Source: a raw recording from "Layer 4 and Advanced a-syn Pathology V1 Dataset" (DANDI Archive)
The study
Alpha-synuclein preformed fibrils, which seed Lewy-like aggregates, were injected into mouse primary visual cortex (V1). Neuronal calcium was then imaged in vivo, in layer 4 at 3-6 months after injection and, in another mouse line, at a later stage of pathology.

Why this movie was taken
It is one of many recordings made to follow V1 activity, not chosen for what it shows; it may be uneventful. It is a visual stimulation run (labelled DG, read as drifting gratings) in a live Scnn1a-Cre:GCaMP8s mouse, 6 months after injection; the file does not say whether fibrils or control. Stimulus times are not stored. Two-photon imaging of GCaMP8s, mainly in layer 4 excitatory neurons: it brightens when they fire and does not label aggregates. Left: fluorescence, fixed contrast. Right: same field, dF/F above each pixel's 30th percentile in this clip, black 0% to white +57%; drops below baseline are not shown, fine speckle is noise and embossed edges are tissue motion. Excerpt of 59.6 s (raw frames 604-1203 of 1500, 10 Hz), 4 averaged per frame, so 0.4 s apart; rigidly aligned (shifts up to 2 px), smoothed; bleaching not corrected. Scale not recorded; orientation may be rotated or mirrored.

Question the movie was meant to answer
During a visual stimulation run, does calcium fluorescence in this V1 field change, and if so where, when and in what pattern?

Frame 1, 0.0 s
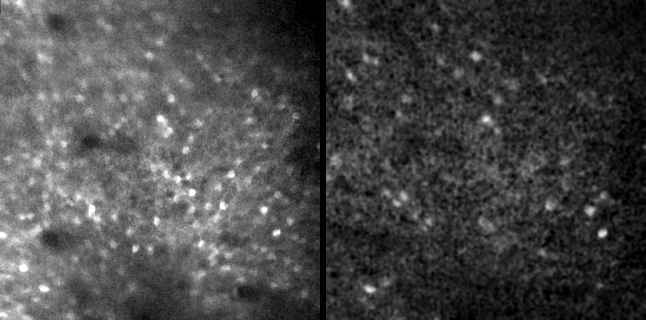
This field holds layer 4 excitatory neurons of mouse V1, packed as small cell bodies within a haze of GCaMP8s-filled dendrites and axons; the dark gaps are probably blood vessels, which carry no indicator. Layer 4 is the main cortical entry point for visual signals from the thalamus. Thalamic and recurrent excitation drives these cells to fire, calcium enters through voltage-gated channels, and GCaMP8s binds it and brightens within a fraction of a second, then dims as calcium is pumped out. In mouse V1, many neurons prefer particular grating orientations, and neighbours often differ, so each stimulus should recruit a scattered subset. The run tests whether that recruitment occurs six months after injection; without knowing the treatment or stimulus times, neither pathology nor stimulus locking can be read directly.

At this moment scattered neurons are active over a raised neuropil. A few dozen or fewer soma-sized spots stand above their own baselines, strongest in isolated cells, with a loose group of moderately active neurons in the close-up, while the field as a whole, mostly neuropil, is about 12% above its usual level, which suggests shared input. Many cells bright in raw fluorescence show little dF/F, so their brightness probably reflects indicator level or resting calcium rather than current firing.

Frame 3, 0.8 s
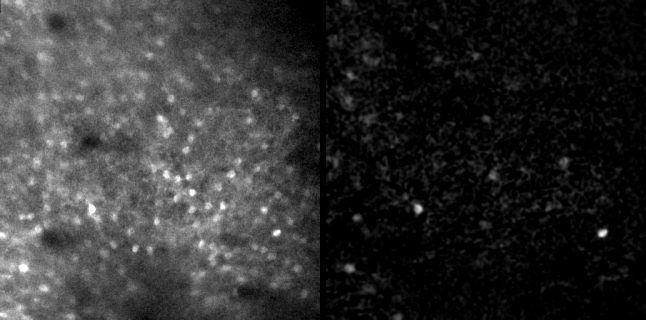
The network is coming down from a broader episode of activity, leaving a few neurons firing. Most cells above baseline at the start dim by 0.4 s and are faint or gone by 0.8 s, and the diffuse neuropil signal drops with them. Loss within a few hundred milliseconds fits calcium being cleared and GCaMP8s releasing it once firing slows, probably as shared drive wanes, though a small focus shift could contribute to the field-wide part.

The decline is not uniform. One isolated neuron stays bright throughout, so it is probably still firing. Another, silent at 0.0 s, switches on by 0.4 s and stays on while its immediate neighbours fade, and two weaker cells nearby rise by 0.8 s. Such cell-by-cell turnover argues against a purely optical change and fits neighbours receiving different inputs, whether stimulus-driven or spontaneous.

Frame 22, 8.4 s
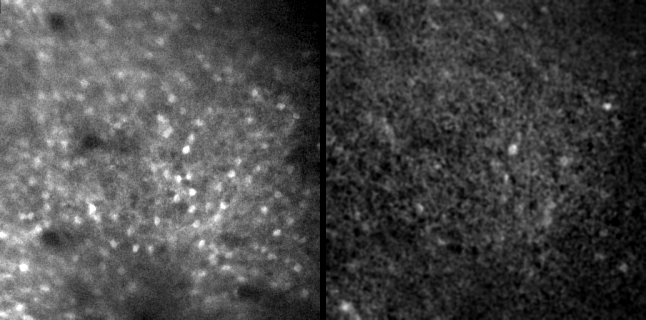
Activity passes between different small sets of layer 4 neurons, and some cells return to it. The two neurons brightest at 0.8 s both fade by 2.0 s; one flares strongly again at 4.8 s and the other is active again at 6.0-7.2 s. A third neuron is bright at 4.8 s, dark at 6.0 s and bright again at 8.4 s, when a central neuron also rises above baseline. Others fire in between: one right of centre is the strongest cell at 2.0-2.4 s, an upper neuron stays active from about 2.0 to 6.8 s, and one in the lower-left corner switches on at 6.4 s and dominates at 6.8 s as the field goes quiet. Such separate transients of one to several seconds suggest intermittent bursts of firing, as recurring preferred stimuli or spontaneous input could produce; these few repeats cannot distinguish them.

Shared signal follows its own course. Around 2.0-3.2 s, several neurons brighten with the neuropil mainly on one side of the field, probably reflecting regional input, though slight tissue motion at 2.0-2.4 s makes faint changes there uncertain. Diffuse signal also rises at 1.2 and 4.4 s and at 6.0-6.4 s, collapses by 6.8 s and returns at 8.4 s with few active somata. That may be activity in axons and dendrites, perhaps linked to arousal.

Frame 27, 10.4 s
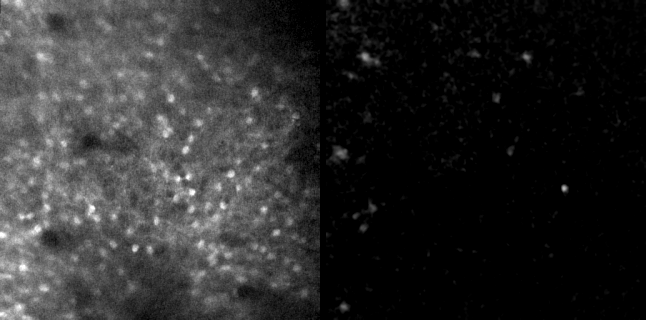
A wider bout of shared activity ends here, and individual layer 4 neurons fire in turn as it fades. At 8.8 s the central neuron is joined by several scattered cells while the neuropil is still raised, so common input probably pushed a small subset past firing threshold together. Most of these cells dim by 9.2 s. A neuron above the central one then switches on, peaks around 9.6 s and decays by 10.4 s, and another, to the right, appears abruptly at 10.0 s and stays bright as the field goes quiet. These staggered onsets during falling neuropil signal are hard to explain by a single field-wide focus change.

The neuropil falls first on the right and lower sides, lingers toward the upper left, partly recovers at 10.0 s and is nearly gone by 10.4 s. Input may therefore have waned unevenly across this patch of V1, though tilt or focus drift could mimic that gradient. The sequence could reflect changing stimuli or spontaneous firing.

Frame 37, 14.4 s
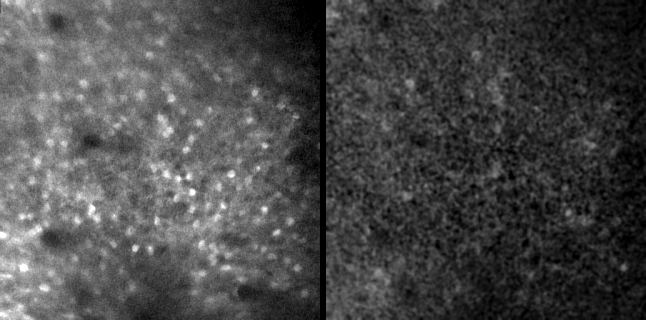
The network shifts from staggered single-cell activity to a small co-active group, goes quiet, and then shows a broad rise in diffuse signal. The neuron left bright at 10.4 s has mostly decayed by 11.2 s, while small groups along the left side persist to 11.6 s. Neuropil then builds from the lower right to about 6% above baseline at 12.4 s, and a different, scattered set is active: one strong neuron left of centre and weaker cells near both lower corners. The neuropil collapses by 12.8 s, yet these cells hold or strengthen and are still visible at 13.2 s before fading at about 13.6 s. Their similar timing despite wide separation suggests shared input selecting particular cells, such as one grating or a spontaneous event, and their outlasting it suggests continued firing or slower calcium clearance in somata.

At 14.4 s the neuropil rises across nearly the whole field but few somata stand out. This is probably widespread, mostly subthreshold drive or activity in incoming and local axons, perhaps arousal-linked. The pattern of cell bodies stays closely in register, so a large focus shift or tissue displacement is unlikely, though a small one cannot be excluded.

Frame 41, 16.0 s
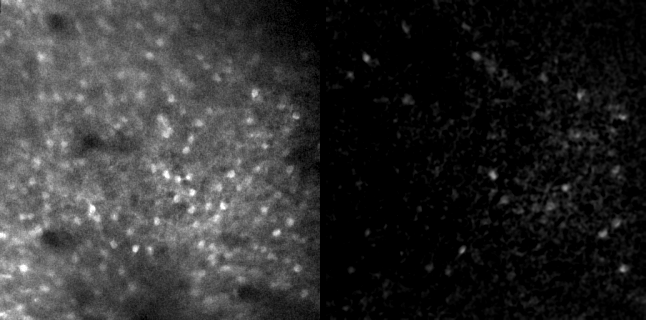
The broad rise at 14.4 s is followed by firing in a scattered set of layer 4 neurons. A few brighten weakly at 14.8 s, and by 15.2 s cells in the upper left, upper middle, centre and lower right are strongly active together over raised neuropil. This supports real shared drive over a focus shift alone, with input probably pushing selected cells past threshold; a grating or a spontaneous network event could do this. Dark-edged structures at 15.2 s show some tissue motion, so weak changes there are uncertain.

Most of this set persists at 15.6 s as neuropil falls; the right-of-centre neuron barely changes, while the central one strengthens. By 16.0 s the neuropil has collapsed, most completely on the left, leaving those two somata at about half their peak but still visible, while one upper-right neuron has brightened. The lingering somata probably reflect continued firing or slower calcium clearance. Part of the abrupt field-wide drop could still be optical.

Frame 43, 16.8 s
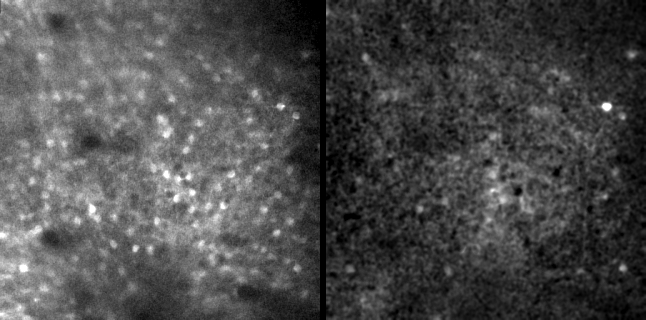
The layer 4 population falls nearly silent, then one neuron fires strongly amid an abrupt field-wide rise. By 16.4 s most of the cells left from the earlier co-active set, including the central one, have dimmed. This suggests their firing had largely stopped and calcium was clearing. A lower-right neuron stays above baseline throughout, and an upper-left one remains weakly visible, so calcium decays or firing continues at different rates from cell to cell.

At 16.8 s a neuron toward the upper right, a different cell from the one that brightened nearby at 16.0 s, goes from near baseline to the brightest in the field within 0.4 s, as a burst of spikes would produce. The neuropil rises by about 13% almost everywhere at once, more around the centre, as shared input could cause. The dark spots among the brightened central cells lie on cell bodies that stay close to their own baselines, so these neurons probably did not join in. The tissue does not move sideways by more than usual; a small focus change cannot be excluded, so the diffuse rise is less certain than the single strong neuron.

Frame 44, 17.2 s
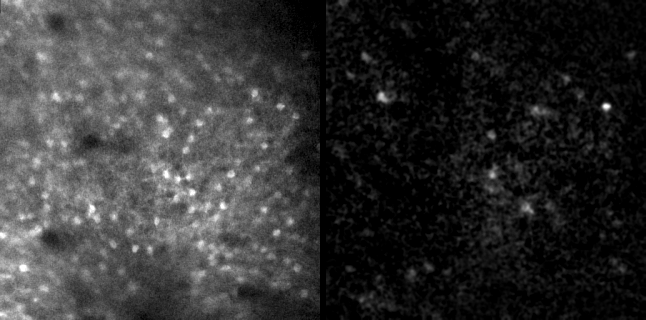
The field-wide rise at 16.8 s is gone within 0.4 s, leaving a small, scattered set of layer 4 neurons active. Diffuse signal falls to near baseline almost everywhere, so the quiet central cell bodies no longer stand out as dark against it. Fading shared input is the simplest reading, although a brief focus change could contribute.

The strong upper-right neuron is still bright but is no longer rising, as expected if its burst has ended or slowed and calcium is clearing. That supports reading it as real firing. Meanwhile an upper-left neuron switches on while the neuropil around it falls, so it was probably driven by its own inputs. One central neuron and another just above it stay above baseline, while the brighter spots just below the central one fade; a cell to the lower right of this group becomes more distinct. Some central brightening at 16.8 s was therefore probably activity of individual cells. The lower-right neuron that had stayed active through 16.8 s has nearly decayed.

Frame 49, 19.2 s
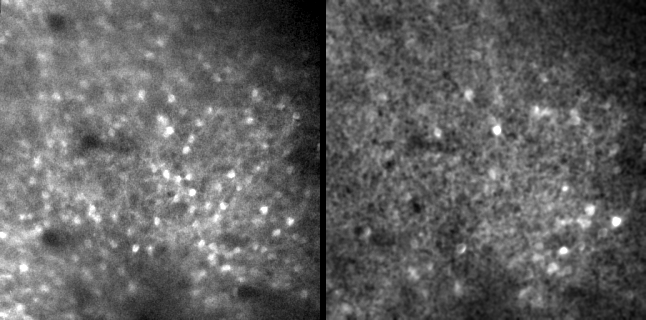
The layer 4 network passes through a deep lull with a few neurons still firing, then is recruited broadly at 19.2 s. Neuropil sinks to or below baseline by 17.6 s, most completely on the left, and stays low through 18.4 s. The upper-left neuron nonetheless remains active until 18.4 s, while the strong upper-right one decays. On the lower right, one neuron switches on at 18.0 s and two neighbours appear at 18.4 s as it dims; by 18.8 s nearly all have faded. Such isolated firing probably reflects cell-specific input.

Within 0.4 s, the field-wide signal then rises from about 1% to 23% above its usual level, and strong somata appear in the upper middle and lower right, including two of those lower-right cells, now brighter than before. This fits shared excitation, from a grating or spontaneous event, reaching scattered cells. The vessel gaps brighten by about the same fraction as the tissue around them, as expected if their signal comes from surrounding out-of-focus neuropil, so they cannot rule out a change in light level; the selective rise of particular somata is the better evidence for activity. One crescent-edged spot suggests slight motion, so some diffuse rise may be optical.

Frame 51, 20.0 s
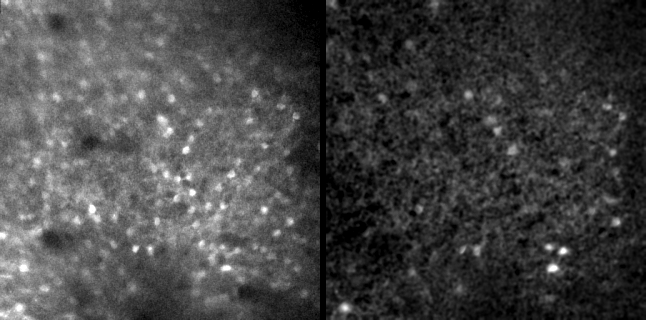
The broad recruitment at 19.2 s declines over 0.8 s, and activity becomes strongest in a tight cluster of layer 4 neurons on the lower right. The field-wide signal falls in steps, from about 23% above its usual level to 18% at 19.6 s and 10% at 20.0 s, still well above baseline, as shared excitation would if it waned. The strong upper-middle neuron and two lower-right cells dim along with it, probably as firing stops and calcium clears.

The cluster runs against this decline. One member stays bright throughout, a second strengthens from 19.2 s and is strong by 19.6 s, and a third, weak at first, is clear from 19.6 s and holds at 20.0 s. Their staggered rise suggests local or shared-preference input outlasting the broad drive, though three cells cannot show that they are connected. A lower-left corner neuron also switches on by 19.6 s and persists, while a few upper cells brighten only briefly.

A left-of-centre neuron is dark at 19.6 s and above baseline at 20.0 s, which is probably its own firing resuming. A lower-middle pair has crescent edges, so slight tissue motion affects those cells.

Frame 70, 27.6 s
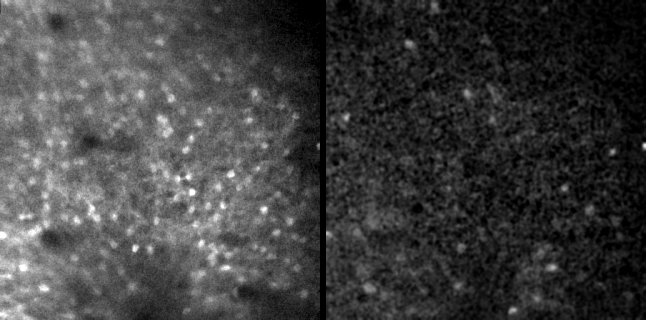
Activity moves from the lower-right layer 4 cluster through a build-up of shared drive, then to a faint field-wide rise with little firing. The cluster is fading by 21.2 s, when most of the field is near or below baseline, but its cells brighten again from 22.0 s, one reaching at 23.2 s at least its earlier peak, so their input recurs. Another lower-right neuron is the brightest cell at 22.0-22.4 s and stays strong to 23.6 s. Neuropil climbs over the same seconds to about 15% at 23.6 s, most on the left, with upper-left and lower-left neurons active. This suggests shared, regionally uneven input, from a stimulus or spontaneous event, although tilt or focus drift could exaggerate the gradient.

The neuropil falls by 24.0 s and surges again across the whole field at 24.4 s. The left-of-centre neuron switches on at 24.0 s, fires through this surge, is the brightest cell after neuropil collapses at 25.2 s, and has faded by 26.4 s.

At 27.6 s neuropil rises broadly but somata stay weak. That neuron sits at its own baseline while its surroundings brighten, so it looks dark because it is silent. The cell bodies keep their positions, so this is probably diffuse shared activity, though a small optical contribution remains possible.

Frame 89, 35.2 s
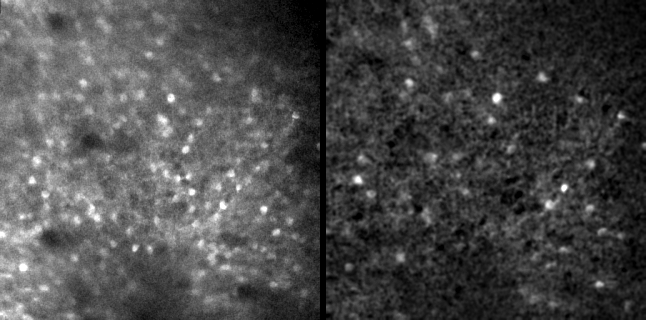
The layer 4 network goes almost silent, then is recruited repeatedly, each time with a different mix of neurons. Diffuse signal drops first on the left at 28.4-28.8 s, and by 30.0 s hardly any cell exceeds baseline. Neuropil is raised again at 31.2 s along with scattered somata, including several in the upper middle, and rises higher, to about 14%, at 32.8 s, when an upper-left neuron and a lower-left corner neuron dominate. Shared drive therefore probably reached changing subsets of cells.

An upper-middle pair switches on strongly at 33.2 s while neuropil is still raised, outlasts its collapse at 33.6-34.0 s and is still active at 35.2 s, when one member is the brightest cell and neurons on the left and right join over raised neuropil. Firing of this pair thus continued between two shared events. Changing gratings or spontaneous events could produce this sequence.

The left-of-centre neuron is silent during the diffuse rises at 27.6 and 31.2 s but active at 28.8 s and again during the 32.8 s rise, so it follows its own schedule and does not mirror the neuropil. Tissue motion is evident at 33.2 s and slight through 35.2 s, so faint changes there are uncertain.

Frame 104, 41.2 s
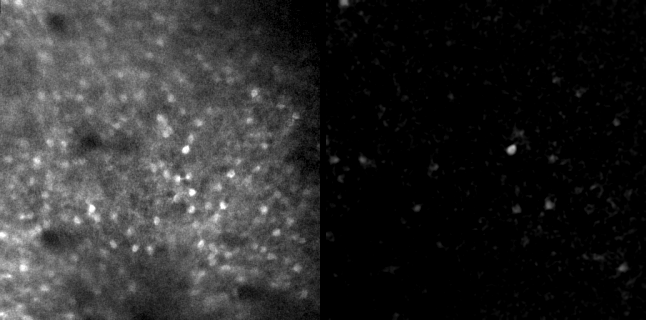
The layer 4 network passes activity from scattered neurons to a left-edge group, then falls almost silent. By 36.0 s the co-active set has thinned and neuropil has dropped mainly on the left; the upper-middle pair remains visible. Neuropil recovers at 36.4-36.8 s, mainly in the lower half, to about 12%. A lower-right neuron switches on at 36.4 s, dominates at 37.2 s and is nearly gone at 38.4 s, consistent with a burst of about 2 s.

Neuropil is then raised on the left while the right is near or below baseline. Within that zone a left-edge neuron becomes the brightest cell by 38.8 s, and a close neighbour joins it; both stay strong to 40.0 s and fade together by 41.2 s. Local or shared-preference input probably drives both, although tilt or focus drift could produce the wider gradient. One right-sided neuron also fires at 38.8-39.2 s against quiet neuropil, so drive is not exclusively regional. A thin process brightens with it, pointing toward the centre, and is lost by 39.6 s while the soma remains visible; it is probably its own dendrite.

Diffuse signal spreads rightward by 40.0 s. A central neuron becomes the brightest cell at 40.8 s and still stands out as the field collapses at 41.2 s. Diagonal streaks at 36.0 s show motion, weakening the faint changes there.

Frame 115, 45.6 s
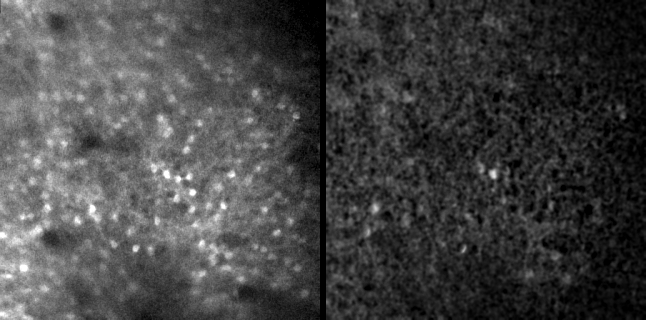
The layer 4 network sinks into its deepest lull so far, then recovers in uneven steps as one central neuron fires twice. The central cell that stood out at 41.2 s has faded by 42.0 s, when almost nothing exceeds baseline and the field as a whole is about 12% below its usual level, so its burst was brief. Diffuse signal returns across much of the field at 42.4 s, shrinks to the left by 42.8 s and to that edge by 43.2 s, then reappears from the lower right at 43.6 s and spreads across the centre and right at 44.0 s. This could be changing regional input, but tilt or focus drift is possible.

At 44.8 s the neuropil falls, yet three neurons stand out: the left-of-centre one, one right of centre and a central cell just below the 41.2 s one. All three weaken by 45.2 s. The central cell, already clear at 44.4 s, then rebrightens to become the brightest at 45.6 s as the diffuse signal rises again, which suggests a second burst. The other two do not recover, so the returning drive reached only some cells. A crescent-edged spot at 45.6 s suggests motion, so the field-wide part of that rise is uncertain.

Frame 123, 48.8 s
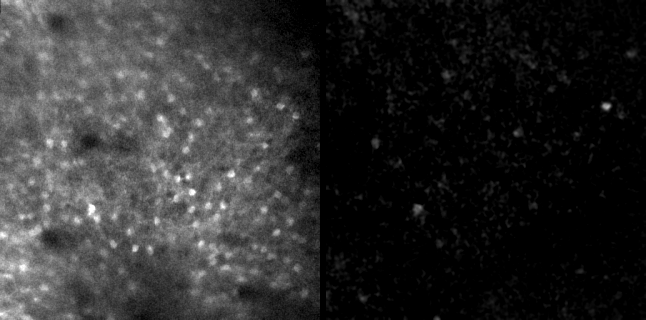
Firing passes from the central layer 4 neuron to other single cells, first over shared activity and then in near silence. The central neuron is still strong at 46.0 s as neuropil falls, but weak by 46.8 s and gone by 47.2 s, so its burst has ended. A lower-left neuron dims at 46.0 s, brightens to a peak at 47.2 s and decays to near baseline by 48.4 s, which suggests renewed firing and then calcium clearance.

Neuropil recovers across most of the field by 47.2 s and collapses by 48.4 s. An upper neuron that switched on at 47.6 s stays bright through that collapse before fading, and one near the right edge builds up to become the brightest cell at 48.8 s. Both were probably driven by their own inputs. The left-of-centre neuron stays at its own baseline through the diffuse rise and becomes active at 48.8 s, another cell firing after the shared drive has gone.

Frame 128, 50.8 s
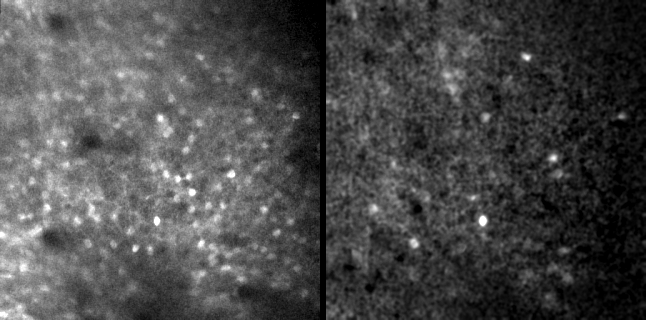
From near silence, scattered layer 4 neurons fire in an overlapping sequence as shared activity returns. Neuropil rises by 49.2 s, while the right-edge neuron dims and an upper-central and a lower-middle cell switch on. The lower-middle neuron strengthens, dips at 50.0 s and climbs to become the brightest cell at 50.8 s, which suggests renewed firing rather than one decaying burst.

A right-of-centre neuron switches on at 49.6 s with a thin process extending toward the central cells. The same cell showed a process in the same direction at 38.8 s, which strengthens the reading that this is its own dendrite, filled with calcium as spikes spread back from the soma. The process is still visible at 50.0 s and fades by 50.4 s while the soma stays bright, as expected if thin dendrites clear calcium faster, though a small focus change could also hide it.

By 50.8 s an upper neuron and a lower-left one have joined over raised neuropil, mostly on the left. The left-of-centre neuron stays slightly below its own baseline and looks dark against that neuropil, so it is not recruited by this event.

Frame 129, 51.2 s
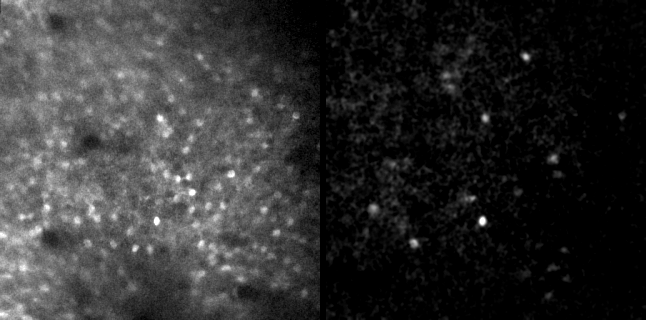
The shared signal collapses within 0.4 s, while most of the recently active layer 4 neurons stay above baseline. Neuropil falls to or below baseline on the right and lower sides and lingers faintly toward the upper left, so common input may have waned unevenly, though tilt or focus drift could give the same gradient.

The lower-middle neuron remains the brightest cell, and the upper-central one holds or slightly strengthens against the falling background, so both probably still fire or have only just stopped. The upper, lower-left and right-of-centre neurons dim but persist, as slower calcium clearance from somata would allow; loss of overlying neuropil signal probably accounts for part of their dimming.

The left-of-centre neuron does not brighten in this lull but falls further below its baseline, so it is simply inactive. The cell bodies stay in register across the drop, so tissue displacement is not evident, though a small focus contribution cannot be excluded.

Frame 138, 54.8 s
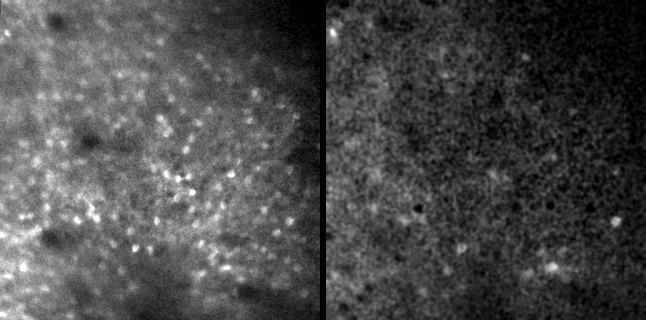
Firing passes to new layer 4 neurons, the network sinks into near silence, and a different scattered set then switches on. By 52.0 s the right-of-centre neuron has a bright close neighbour, and a central cell and two upper-right cells have joined them over raised neuropil. The central cell is weak again by 52.4 s, consistent with a short burst, while the right-of-centre pair outlasts the neuropil collapse at 52.8 s and is nearly gone by 53.6 s. The lower-middle neuron decays over about 1.6 s, so its burst has probably ended.

A lower-left neuron fires almost alone at 53.6 s, probably from its own inputs. At 54.0 s the field as a whole drops to about 11% below its usual level, one of the two deepest lulls so far. Diffuse signal then returns, strongest on the left by 54.8 s, as an upper-left edge neuron and cells on the right and lower right brighten. Shared drive probably contributes. The left-of-centre neuron, active at 52.8 s, stays near its baseline and so looks dark against the raised neuropil, another sign that the drive reaches only some cells.

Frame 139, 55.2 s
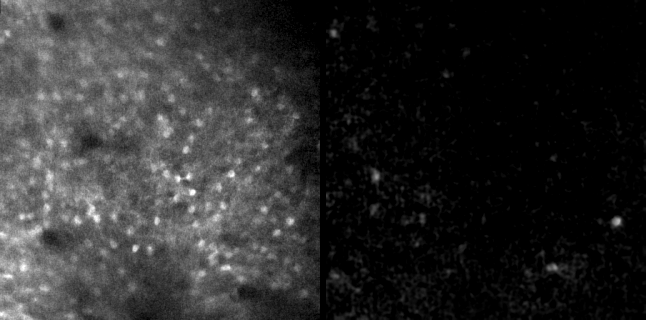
The layer 4 population drops back to near silence, leaving only a few neurons above baseline. Neuropil falls across almost the whole field within 0.4 s, most completely on the upper right, with only faint signal lingering on the left and along the lower side. Waning shared input can explain this: in mouse V1, jGCaMP8 signals have median half-decay times of about 0.1 s for the faster variants, and somewhat longer for GCaMP8s (PMC10060165), so a fall this quick needs no focus shift. The cell bodies stay in register, although a small optical contribution cannot be excluded. A ring-shaped lower-middle soma also fades and the left-of-centre neuron drops below its baseline, as expected if weak drive to them has stopped.

The right-side neuron holds its signal and is now the brightest cell, so it is probably still firing or has only just stopped. The lower-right and upper-left edge neurons dim but persist, consistent with calcium clearing after a burst. A left-side neuron barely distinct at 54.8 s also stands out as the neuropil around it drops, probably reflecting activity of its own.

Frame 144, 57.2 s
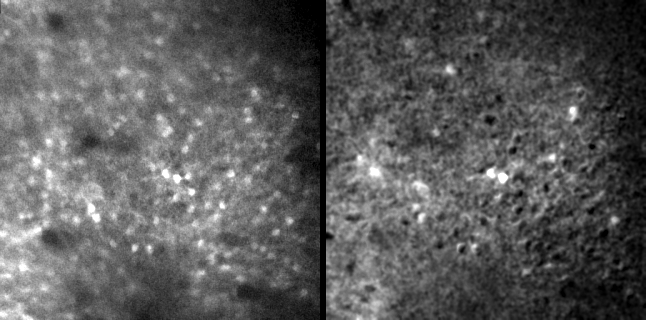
The layer 4 network passes through near silence, then is recruited strongly at 57.2 s. The right-side neuron that dominated at 55.2 s is dimmer at 55.6 s, holds about that level at 56.0 s and then fades into the background, so its burst had probably ended. At 55.6-56.0 s almost nothing exceeds baseline except that cell, its neighbours and faint signal toward the lower right.

Diffuse signal returns across the field at 56.4 s and holds through 56.8 s, with the left-of-centre neuron active and a central cell weakly so. Within the next 0.4 s, that central cell and its immediate neighbour become intensely bright, a left-side soma at or beside the one seen at 55.2 s flares, and upper-middle and upper-right cells join; the right-side neuron also brightens again. Shared excitation, from a grating or spontaneous event, probably pushed this scattered set past firing threshold.

Dark-edged somata appear at the same moment, mainly in the right and lower parts, so motion probably inflates the neuropil rise. The bright, solid somata are more convincing, though motion may exaggerate their amplitude.

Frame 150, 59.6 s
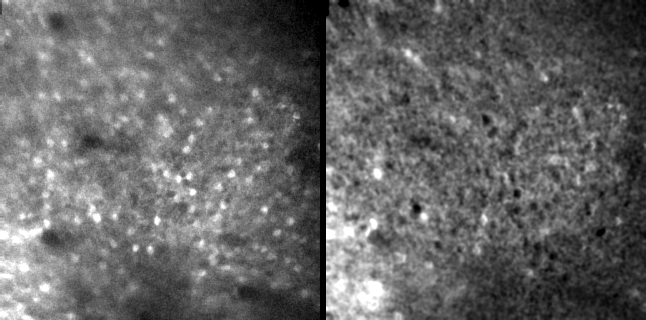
The broad recruitment at 57.2 s subsides only partly, and one left-side layer 4 neuron stays active before fluorescence rises further in the lower-left corner. The field-wide signal falls from about 20% to 15% by 58.0 s, still high, then climbs to about 25% at 59.6 s. One member of the central pair is almost gone by 58.0 s; the other dims steadily and is nearly lost by 58.8 s, so their bursts probably ended at different times. The left-side neuron peaks around 57.6 s inside a bright halo, probably nearby processes or out-of-focus signal. The halo fades but the soma stays bright to 59.6 s, longer than one brief burst would predict, suggesting continued firing. A neuron beside the left-of-centre one also brightens again at 58.4-58.8 s.

The lower-left corner, already raised at 57.2 s, dips at 58.0 s and brightens from 58.4 s, most at 59.6 s. Regional input could contribute. The left-of-centre neuron looks dark only because it stays near its own baseline beside an active neighbour, but the tissue is visibly displaced and distorted again by 59.6 s, so motion, tilt or focus drift may explain much of the rise.

Overall, activity is sparse, shifting and intermittently shared, but stimulus locking remains untested.

